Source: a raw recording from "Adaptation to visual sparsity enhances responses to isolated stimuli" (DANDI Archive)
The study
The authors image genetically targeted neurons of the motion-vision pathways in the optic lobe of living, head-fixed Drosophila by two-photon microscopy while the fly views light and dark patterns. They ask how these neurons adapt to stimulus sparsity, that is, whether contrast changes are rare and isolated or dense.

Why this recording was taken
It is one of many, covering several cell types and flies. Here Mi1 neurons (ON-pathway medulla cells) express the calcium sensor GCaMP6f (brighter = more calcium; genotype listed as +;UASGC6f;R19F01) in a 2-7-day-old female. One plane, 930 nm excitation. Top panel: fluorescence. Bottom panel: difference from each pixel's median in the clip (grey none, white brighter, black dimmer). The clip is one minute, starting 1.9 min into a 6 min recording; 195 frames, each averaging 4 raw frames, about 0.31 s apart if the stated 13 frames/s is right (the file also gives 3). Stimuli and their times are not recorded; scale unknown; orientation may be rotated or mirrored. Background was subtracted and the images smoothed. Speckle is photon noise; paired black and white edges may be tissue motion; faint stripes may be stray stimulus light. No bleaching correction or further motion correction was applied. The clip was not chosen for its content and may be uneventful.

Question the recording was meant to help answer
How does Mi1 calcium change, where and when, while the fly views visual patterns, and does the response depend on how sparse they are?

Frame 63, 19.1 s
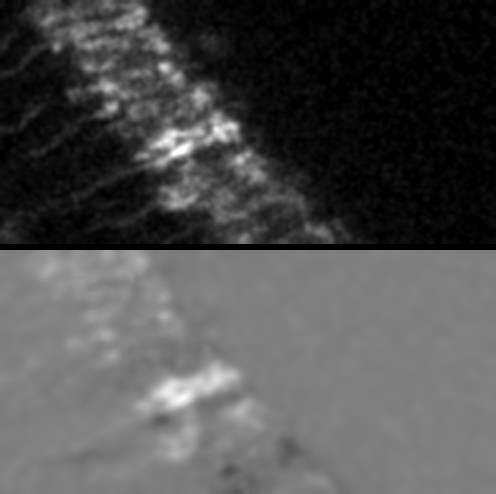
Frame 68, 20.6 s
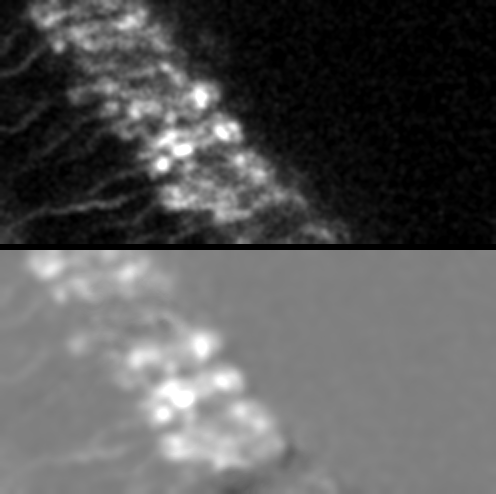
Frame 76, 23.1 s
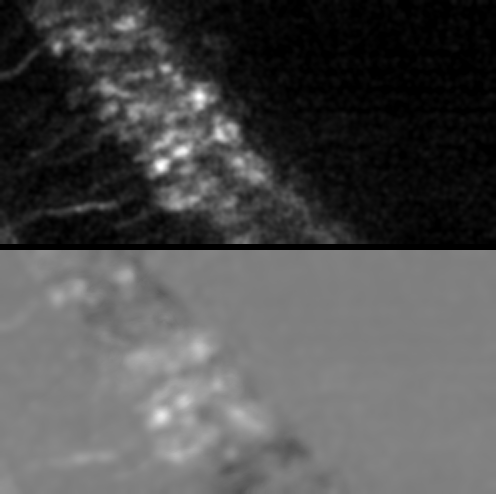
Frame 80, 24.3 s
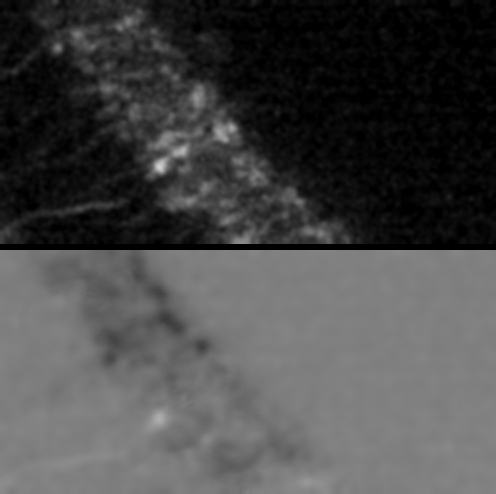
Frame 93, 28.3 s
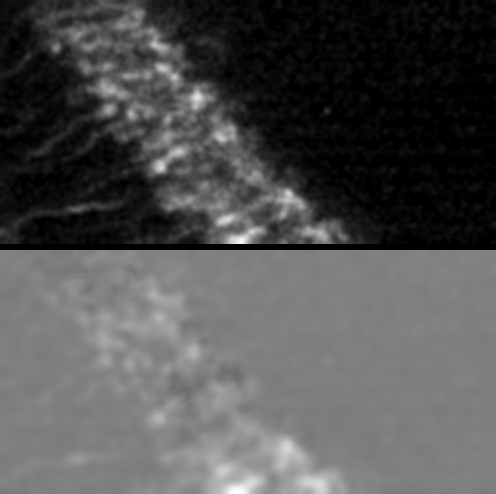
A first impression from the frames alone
Columns most active just before the 22.5 s change are weakest afterwards, and quiet columns become the strongest. Seen: from about 19.7 to 22.5 s calcium is high in the central block and upper-end group, while the upper-middle and lowest columns are only slightly raised or below median. From 24 to about 36 s this largely inverts. The central strip and its outer-face varicosity are among the darkest sites at 25.5, 28.9 and 32.3 s, and the upper end is low at 24.3, 25.5, 27.1 and 33.8 s. The upper-middle columns respond at 25.5, 27.1, 30.5 and 35.7 s, and the lowest at 23.7 and 28.3 s. The notes follow each group separately and do not remark on this complementarity. Established: Mi1 shows contrast adaptation in other work. Inference: local, history-dependent gain lasting seconds would produce this, but so would a new pattern that happens to brighten other columns. Subtracting the median also makes bright varicosities show larger deficits.

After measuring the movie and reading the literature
Apparent swap of active columns is mostly baseline artefact
In a fly's visual brain, columns that were brightest before a sudden change looked weakest afterwards, but nearly all columns simply dimmed, and the apparent swap is about what comparing each column with its own clip-wide median produces.

The test that would decide this, alignment to the stimulus, cannot be run: no log exists. Tests that could be run went against the finding as written.

Mi1 cells form a row of columns, each viewing one point of the visual field. The first reader saw that columns most active just before 22.5 s looked weakest for the next twelve seconds while quiet ones became strongest, and suggested local gain that depends on recent history.

Seen: the central block and upper end are clearly high at 19.7-22.5 s. Relative to the clip median, before and after are inversely related across 18 column-oriented bands, r = -0.67. But this is mostly a fall: 14-15 of 18 bands go from above to below baseline and 0 of 18 go the other way. The lowest columns, said to become strongest, are darker than the central strip at 25.5 and 27.1 s and peak in one event at 28.3 s.

The inversion depends on the baseline. With independent baselines r is +0.28 or +0.12, and raw brightness is positively related, +0.56. Giving each band another band's later trace still returns -0.69, -0.56 or -0.42 on average, depending on scaling. A median over a clip with two unlike states is raised in columns the first state favours. So excerpting one minute and displaying difference from its median could have produced the picture; averaging four frames and smoothing would not, but smoothing and single-plane view make neighbouring bands less independent.

Against my reading: one null scaling puts the observed value at 0.08; some early windows predict nothing (-0.08 to -0.19); and fluctuation gain at 24-36 s is lower in previously active bands, r = -0.74 (p 0.056; 24-30 s p 0.028), weaker at 36-49 s, and specific mainly to the windows just before the change. A subtractive baseline cannot explain that. It is one transition, found after the main test failed, and 0 of 3 other Mi1 movies show it; equally negative windows occur elsewhere by themselves. A positive control shows that a 30% gain loss would shift the level test to between -0.03 and -0.34, whereas 10% would barely register, so weak adaptation is not excluded.

Untested: whether the two states are stimulus blocks, and any mechanism. I claim this only for 18 bands in one plane of one fly.

The nearest opened paper, PMC8438216, infers local adaptation from a downstream wide-field cell. What would be new, direct column-level history dependence in Mi1, is left as a weak lead. The source abstract does not mention it; the paper was not available.

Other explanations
1. Local, history-dependent gain loss for seconds. For: fluctuation gain relation, r = -0.74 at 24-36 s, which is negative for the windows just before the change (-0.65 at 18-21 s, -0.73 at 21-24 s) and positive for most older ones (+0.44 to +0.70), though -0.46 at 12-15 s. Against: level with independent baselines +0.28; simulated 30% loss would give -0.03 to -0.34, although a 10% loss would hardly show; the lowest bands were about +0.5 above median at 15-17.5 s with later fluctuation among the largest; 0 of 3 movies. About 8%.
2. New drive moved to other columns. For: upper-middle columns at 25.5-27.1 s and lowest at 28.3 s respond as separate events. Against: no band's mean level rises over 24-36 s. Untestable without the log; may account for the single events and the gain relation.
3. Fixed differences between columns. For: amplitude at 24-36 s correlates 0.72 with that at 0-16 s. Against: partial r of -0.64 after controlling for it. Possible part of the residue.
4. Tissue motion. Against: the 3 px step is at 49.5 s, and a baseline excluding it gives the same r. Slow focus change is not excluded. About 4%.

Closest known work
PMC8438216 (opened, passages) is the nearest opened: local versus wide-field motion adaptation in fly HSE cells. Same: position-specific adaptation of fly visual inputs. Differs: inferred by electrophysiology from a downstream wide-field cell with controlled stimuli. New would be direct sight of it across Mi1 columns, which this clip does not establish.
PMC11450186 (opened, passages): rapid luminance gain control with spatial pooling in Drosophila. Same: early visual gain control. Differs: luminance, other cells, no seconds-long column history.
PMC7003801 (Matulis et al. 2020, heterogeneous temporal contrast adaptation in Drosophila direction-selective circuits): not openable; known only by title from reference lists.
PMC10213501 (review, opened): terms matched only a reference.

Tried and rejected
Seven baselines; sliding windows (mean r +0.20, about -0.6 for windows starting 18-20 s); broken-history nulls with three scalings; amplitude as SD and percentile range (the latter -0.52); partial correlations and exclusion of the lowest bands, where relations stay at -0.65 (amplitude) and -0.75 (median level); injected adaptation as positive control; band counts and leave-one-out gain. Gain in sliding windows: most negative at 19.5 s in this clip (-0.65 of 20 windows, mean +0.09), but other movies reach -0.70, -0.73 and -0.97 at some windows, so one strongly negative window is not unusual. The change at about 53 s was not tested because the plane had moved.

